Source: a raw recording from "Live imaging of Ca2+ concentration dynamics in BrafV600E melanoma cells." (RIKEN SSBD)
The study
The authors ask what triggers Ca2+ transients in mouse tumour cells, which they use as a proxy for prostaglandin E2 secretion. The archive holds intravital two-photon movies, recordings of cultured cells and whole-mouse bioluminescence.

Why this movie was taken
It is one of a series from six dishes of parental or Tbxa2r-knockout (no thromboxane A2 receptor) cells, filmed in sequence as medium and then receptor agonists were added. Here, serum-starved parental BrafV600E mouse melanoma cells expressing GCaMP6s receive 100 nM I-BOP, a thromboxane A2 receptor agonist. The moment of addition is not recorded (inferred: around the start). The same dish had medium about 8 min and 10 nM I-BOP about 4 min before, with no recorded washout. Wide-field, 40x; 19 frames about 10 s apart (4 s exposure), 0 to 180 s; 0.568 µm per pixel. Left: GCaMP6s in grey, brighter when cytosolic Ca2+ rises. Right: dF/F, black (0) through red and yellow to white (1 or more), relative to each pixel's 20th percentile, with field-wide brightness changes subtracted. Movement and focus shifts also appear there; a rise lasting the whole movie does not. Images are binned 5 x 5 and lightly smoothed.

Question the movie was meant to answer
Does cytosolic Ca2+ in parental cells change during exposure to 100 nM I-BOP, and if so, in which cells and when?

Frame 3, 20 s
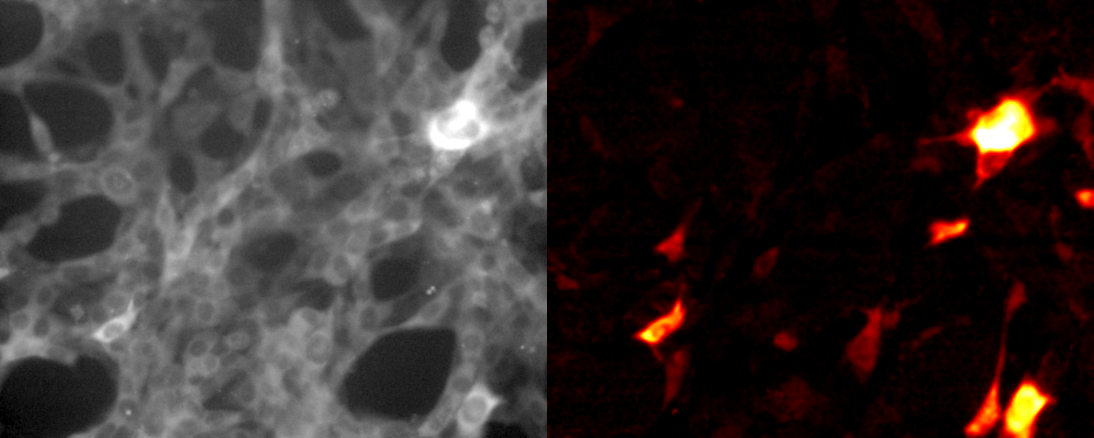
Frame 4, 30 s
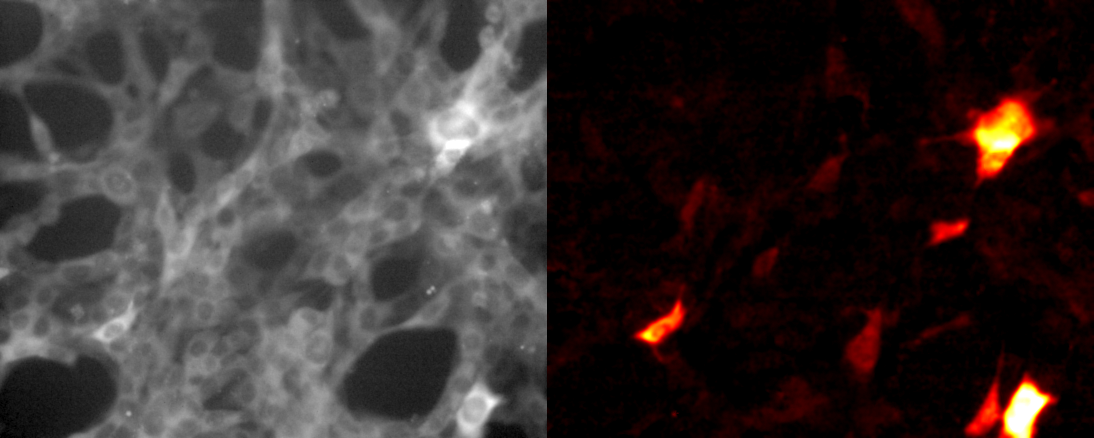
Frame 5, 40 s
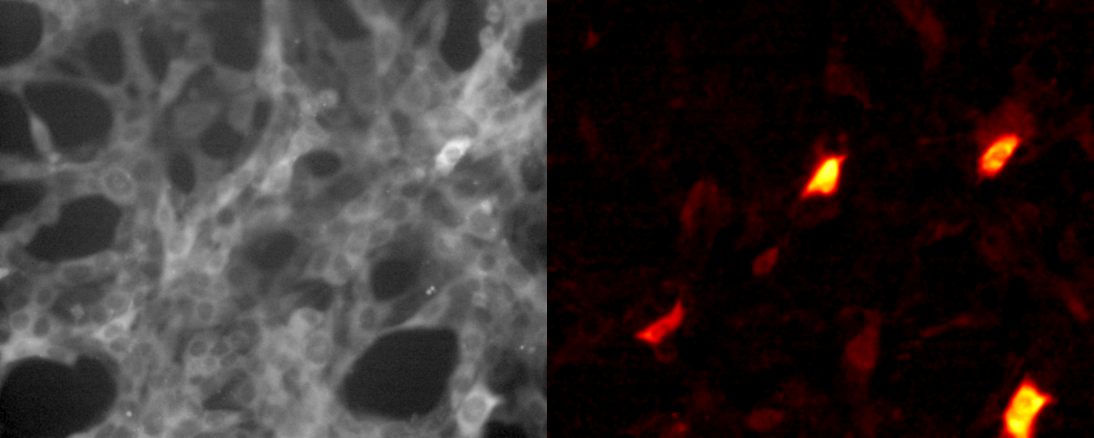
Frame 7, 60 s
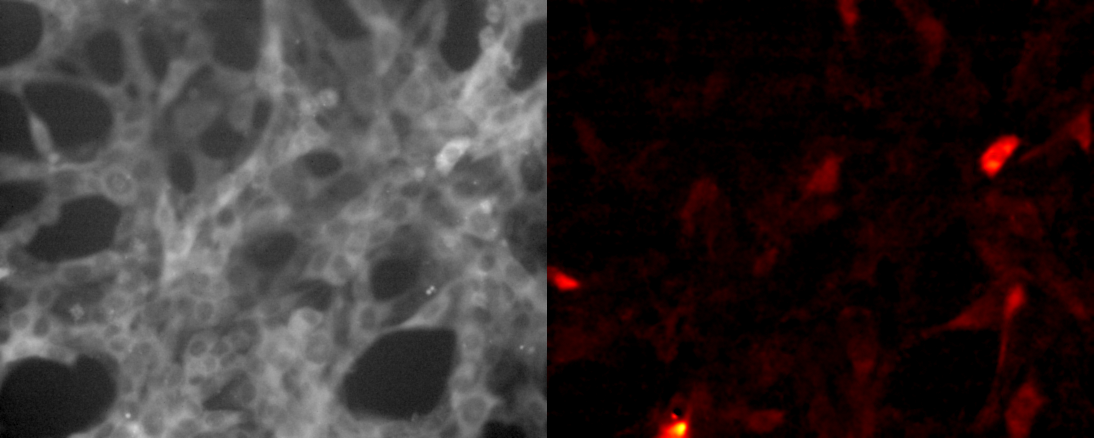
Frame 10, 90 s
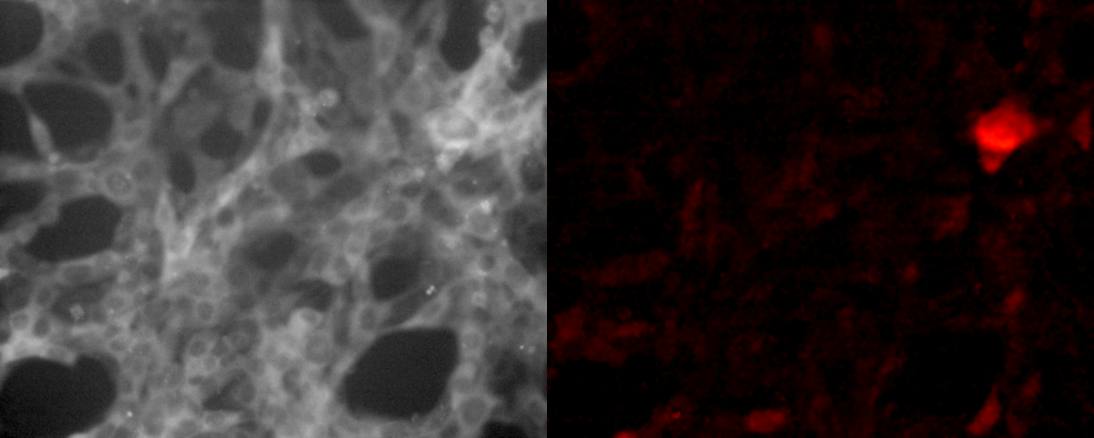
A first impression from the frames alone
The oval cell shows a weak rise during both broad-cell transients but fires fully only after the first. Seen: at 20 s the oval cell has a weak signal with a dim centre, and by 30-40 s it is high. At 100-110 s it shows a similar weak, dim-centred signal under the saturated broad cell, then fades by 120-130 s without firing. Glare alone is a poor explanation, because at 0 s the broad cell is also saturated while the area between its processes, where the oval cell lies, is dark. Inference: Ca2+ or IP3 leaking through gap junctions, or a released factor, may raise the oval cell to a sub-threshold level. The second attempt may fail because the cell cleared its long first transient only around 80-90 s and is still refractory. This would be a conditional hand-off between cells.

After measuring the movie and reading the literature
A cell's "second weak rise" is mostly afterglow
A melanoma cell lying against a brighter neighbour really did light up over the first 30 seconds of the movie, but the weak glow it showed during the neighbour's second flash was mostly its own first signal still fading, not a failed second attempt.

The tests that would establish a conditional hand-off, gap-junction block, controlled delays and faster or confocal imaging, cannot be run here, and the test that could be run, whether the oval cell rises again, came out against it. Everything below concerns one pair of cells and two transients of the broad cell.

The first half of the observation is real (1 of 2 broad transients). At 0 s the broad cell is saturated, yet the free part of the oval cell is at its lowest; it then climbs over 10, 20 and 30 s while its neighbour changes much less until 30 s. Leakage fitted on later frames predicts about 0.02 above rest, against a rise of more than 0.3. The weak, dim-centred signal at 20 s is most simply the rising edge of the oval cell's own transient.

The second half fails (0 of 1). The oval cell fades slowly and is still at about 40% of peak when the neighbour fires again at 90 s; it had not cleared. Through 100-110 s it stays below its 80 s level, and difference images show it losing signal while the neighbour and a thin spur on the oval's edge gain it. Adding a rise of 0.02 in the test would have turned the fall into a rise. The apparent second response is afterglow framed by the spur.

Against this reading, the decay pauses at 100-110 s by about 5-7% of the first rise. The excess is even across the oval cell and is not matched on a process-free side of the broad cell. It could be irregular decay, spill near the spur, or a small Ca2+ input; decays elsewhere fit a single exponential too poorly to decide.

Display processing contributes: dF/F is relative to each pixel's 20th percentile and clipped, so a long tail shows as a weak signal; binning and wide-field blur add the spur and broad-cell light; 10 s sampling with 4 s exposure hides the order of onset.

Whether the first transient was passed on is undecided. In this movie 1 adjacent pair fired within 40 s against 0.93 expected (p=0.695), a weak test. One of five other movies has a process followed 30 s later by an adjoining cell, perhaps one cell; none showed a failed second hand-off, but the detector missed visible cases.

The record is silent on cell pairs and the source paper was not found. The nearest opened work is prostaglandin-mediated PKA activation around Ca2+-active MDCK cells (PMC10945702) and modelled subthreshold responses in astrocytes (PMC2928752). I score the finding low.

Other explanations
The pause (percentages are judgements):
1) Irregular decay or model mismatch, about 50%. For: in a check a single exponential leaves positive residuals of at least 6.4% of amplitude (the oval's own largest) in 27 of 35 other bright components. Against: many of those come from misfit near the peak or repeat firing, and the single exponential is a poor standard.
2) Optical spill, about 40%. For: joint fit coefficient 0.053 +/- 0.014 is large enough. Against: the process-free side shows about none beyond 8 px, and frame 1 shows the oval at rest under the saturated neighbour. Scatter near the spur may differ.
3) A small Ca2+ input from the broad cell, about 10%. For: flat across the oval and timed with the broad transient. Against: no net rise, 1 trial.
The first rise:
4) A real hand-off from broad to oval, about 25%. For: contact, order, and one similar sequence in WT2. Against: 9 of 25 detected onsets were already bright in frame 1, adjacency equals chance in this movie (only 1 pair, low power), and agonist was probably added near the start. Independent firing explains it as well.

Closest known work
PMC10945702 (passages opened), nearest experimental paper: Ca2+ transients in single MDCK cells cause PGE2-mediated PKA activation in neighbours; its GCaMP6s analysis counts adjacent cells firing simultaneously as one transient, and it reports no radial PKA spread in melanoma tissue. Same: signalling from a Ca2+-active cell to neighbours. Differs: PKA readout, no failed second Ca2+ hand-off in the passages read.
PMC2928752 (passages opened), nearest for the concept: astrocyte network model with subthreshold Ca2+ changes and propagation failure. Differs: simulation, astrocytes.
PMC5640625 (abstract only): astrocyte Ca2+ waves by gap junctions and ATP. Differs: mechanical stimulation, astrocytes.
Nothing is left as new, because the second response itself is not there as described.

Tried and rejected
Glare as the cause of the first rise: rejected. Drift: rejected, <=0.1 px. Spill as the full account of the pause: not established. Decay residuals in other cells as a noise standard: of limited use, single exponentials fit most of them badly. Coupling statistics across movies: inconclusive, false pairs and missed cells. Limits: the unmixing assumes frame 1 holds no oval signal, and the constant in the joint decay fit hit zero, so its leakage coefficient is rough. Not possible here: unmixing of raw data, confocal sections, faster sampling, gap-junction block, controlled delays, and earlier movies of this dish.

